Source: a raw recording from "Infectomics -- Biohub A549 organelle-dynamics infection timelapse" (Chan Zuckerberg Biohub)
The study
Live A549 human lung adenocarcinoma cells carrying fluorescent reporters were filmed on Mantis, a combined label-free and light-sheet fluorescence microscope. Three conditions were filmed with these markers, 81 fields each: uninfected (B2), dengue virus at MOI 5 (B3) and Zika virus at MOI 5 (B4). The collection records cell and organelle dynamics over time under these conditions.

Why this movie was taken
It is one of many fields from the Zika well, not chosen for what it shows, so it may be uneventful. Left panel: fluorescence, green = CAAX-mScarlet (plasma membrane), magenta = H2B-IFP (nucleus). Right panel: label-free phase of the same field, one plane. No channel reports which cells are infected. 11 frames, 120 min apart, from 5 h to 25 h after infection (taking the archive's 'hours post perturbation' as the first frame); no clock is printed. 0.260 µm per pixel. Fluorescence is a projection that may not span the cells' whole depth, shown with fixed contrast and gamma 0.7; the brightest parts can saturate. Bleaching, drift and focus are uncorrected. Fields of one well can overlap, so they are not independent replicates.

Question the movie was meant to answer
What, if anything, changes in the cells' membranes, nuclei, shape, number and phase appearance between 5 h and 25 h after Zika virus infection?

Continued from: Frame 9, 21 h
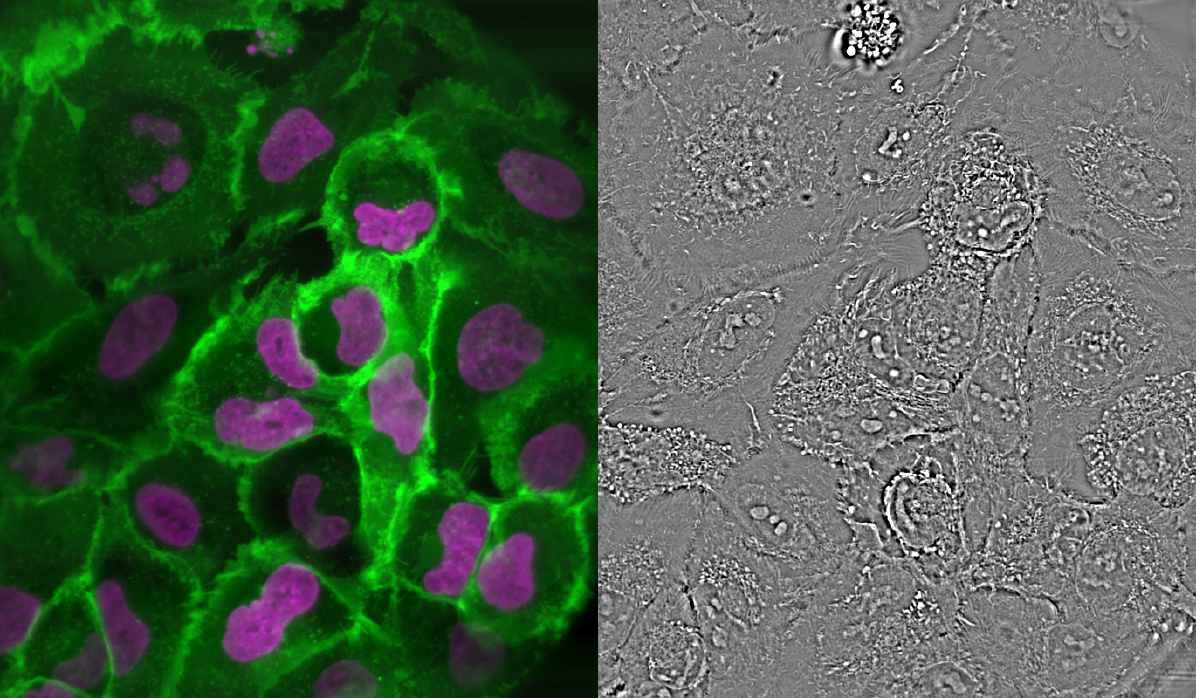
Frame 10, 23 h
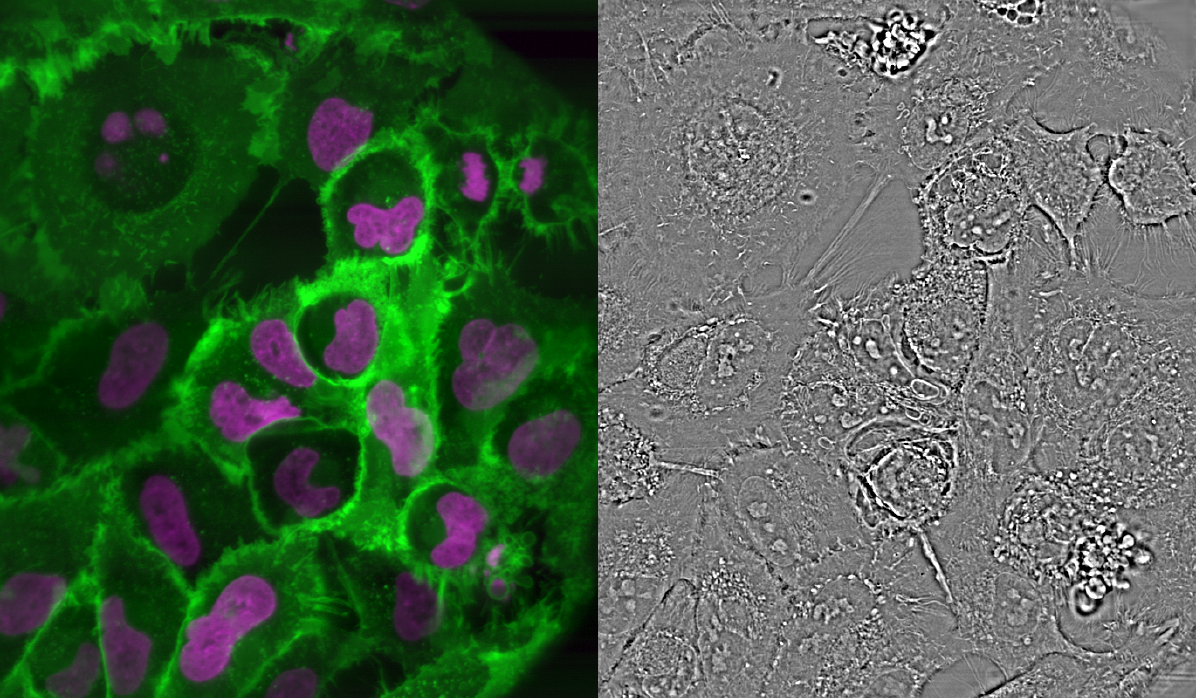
Death and division now occur side by side. In the lower-right pair, one cell has broken within two hours into CAAX-bounded blebs and compact H2B fragments that are strongly refractile in phase. This second death also fits apoptosis, with Zika a possible but unproven trigger. At the upper right, where one oval nucleus lay at 21 h, two small, dense, parallel chromatin bars now sit in separate spiky-edged bodies. They are probably late-mitotic daughters respreading, and would be the first clear division here, so at least one cell still completes the cycle.

The dying cell's neighbour survives, but its nucleus now curls around a rounded CAAX-poor zone. The dim nucleus has tightened from an L to a C in the same way, and the upper and central compact cells keep theirs. Recurrence and persistence make an organised perinuclear compartment likelier than passing contact alone. Zika-remodelled ER is one candidate, but crowded uninfected cells filmed in parallel also hold nuclei curled beside CAAX-poor zones at this time, so Golgi, centrosome or contraction may suffice.

The large flat cell's nuclear bodies look smaller and rounder, and a bright micronucleus, present in it since early in the movie, now stands apart. Their H2B signal has fallen further, so some chromatin probably lies outside the projection. The cell remains spread.

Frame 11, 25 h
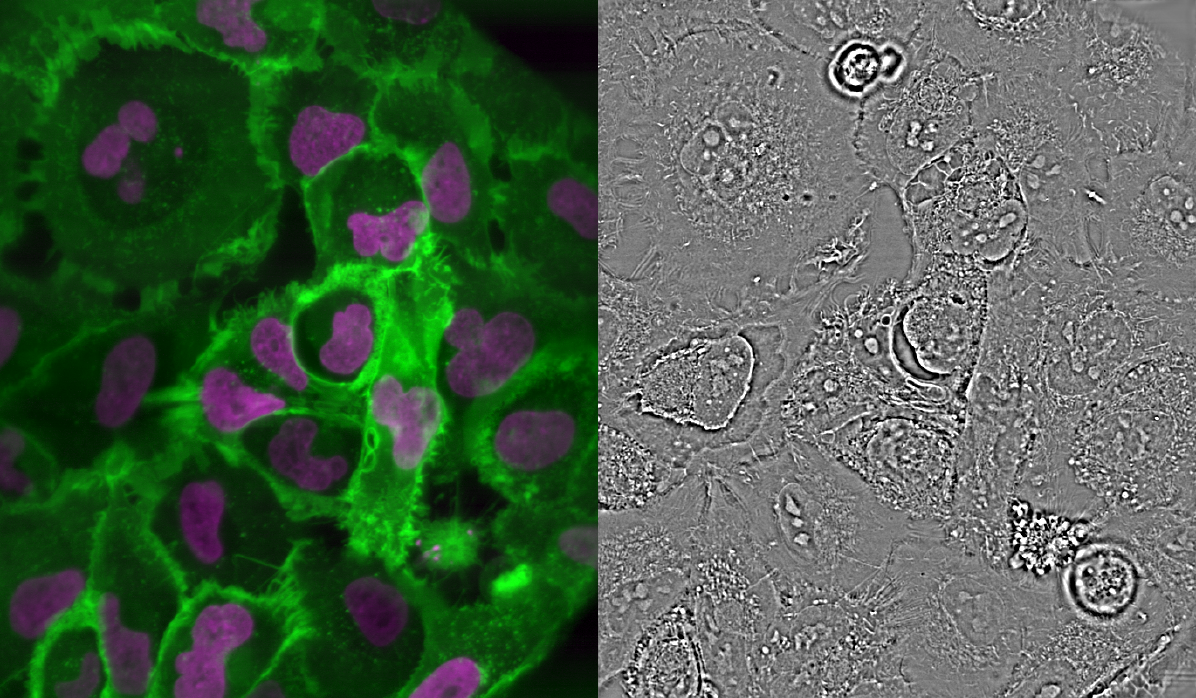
The dividing cell has completed mitosis: the chromatin bars at the upper right have become two smooth nuclei in spread cells, with nucleoli visible again, confirming the earlier reading.

The neighbour of the dying cell probably died too. Its curled nucleus is gone, leaving a gap with small H2B fragments in a refractile cluster, while a round body with CAAX but no clear H2B lies beside it. Which remains belong to which cell is uncertain, and detachment is possible.

The dim-nucleus cell has lost its contracted rim and flattened into a wedge, yet its nucleus still curls around a CAAX-poor zone, which weakens contraction as the main cause there. The upper compact cell has coarse, vacuole-like compartments in phase. Both fit Zika remodelling but do not prove it.

The large flat cell's nuclear bodies have enlarged, with nucleoli visible again, and their total H2B signal has doubled in two hours to near its 17 h level. Lobes moving back into the projected depth explain this best, arguing against apoptosis and leaving no clear sign of mitosis.

By 25 h, death and curled nuclei have appeared alongside continued division. Uninfected fields filmed in parallel also contain curled nuclei in CAAX-rimmed cells, fragmented cells and mitoses, so none of these alone can be assigned to Zika.

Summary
A549 cells grip the glass and one another, and their crawling, spreading and contraction reshape both membrane and nucleus. From 5 to 9 h they mostly moved, leaving probable retraction fibres and covering gaps, while granule-packed cells survived. In a binucleate cell, a compact micronucleus became a faint H2B ring by 9 h, inside a newly gathered CAAX-positive patch. The patch shrank by 15 h and was gone by 17 h, but the faint body remained, probably as a ruptured micronucleus. One nucleus curved around a gap at 5 h, smoothed, indented at 11 h, straightened by 15 h and bent again at 17 h, so some deformation is reversible and recurrent.

From 13 to 21 h several cells compacted against their neighbours, and their nuclei increasingly curved around CAAX-poor zones. One cell died between 19 and 21 h, breaking into refractile spheres with H2B fragments, probably by apoptosis. A second broke up by 23 h, and its neighbour probably died by 25 h. Late-mitotic daughters appeared at 23 h and had respread with smooth nuclei by 25 h. Most cells stayed attached with uncondensed nuclei, so survival, division and death coexisted.

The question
The movie answers this partly: it shows what changed, but not what Zika caused. Membranes changed from broad sheets to thick rims in several compacted cells (13–21 h). Some nuclei became persistently curled (21–25 h), and vacuole-like compartments appeared in one cell by 25 h. Two deaths and one probable death (19–25 h) set against one clear division (21–25 h) give no reliable trend in number, because cells also cross the field edges. H2B dimmed in three uninfected fields too, so it is probably bleaching or another shared imaging effect. Granule-packed cells were already present at 5 h, so granularity alone is not a late effect. The uninfected fields also show CAAX-rimmed cells, curled nuclei, fragmented cells and mitoses, so none of these is specific to infection. In other work A549 titre rose sharply from 16 h, yet at 24 h, at a lower dose, only 30% of cells were infected and no death was visible (PMC8265652). Attribution needs an infection marker and counts across many fields.

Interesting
First, several nuclei curled around CAAX-poor zones, and one stayed curled after its cell flattened. In other cells Zika gathers most ER into one compartment beside a bean-shaped nucleus by 24 h (PMC8699624), and in infected A549 cells its replication vesicles cluster on one side of the nucleus (PMC13288479). But crowded uninfected cells here curl their nuclei in the same way at 21–25 h. I am confident of the shape, not the cause. Staining for dsRNA, viral NS3, ER and Golgi, with counts of curled nuclei in both wells, would separate these.

Second, the binucleate cell's micronucleus lost its compact H2B signal as membrane gathered on it for several hours, while the large flat cell's micronucleus stayed compact and gathered none. Envelope rupture followed by membrane invasion or autophagy would fit; my confidence is moderate for rupture and low for what followed. Lamin, cGAS, ER and LC3 reporters would test it. The flat cell's nuclear lobes seemed to separate at 21 h, but their H2B signal fell to about 40% of its 17 h level by 23 h and recovered by 25 h, so movement out of the projected depth is likelier than mitosis without division.

Third, by 25 h the central compact cell sits in a CAAX-rich ring with a crescent-like border in phase, indenting the binucleate cell. It might be partly engulfed, as in entosis, or merely tightly pressed; my confidence is low. Optical sectioning with differently labelled cells and ROCK inhibition would test this.

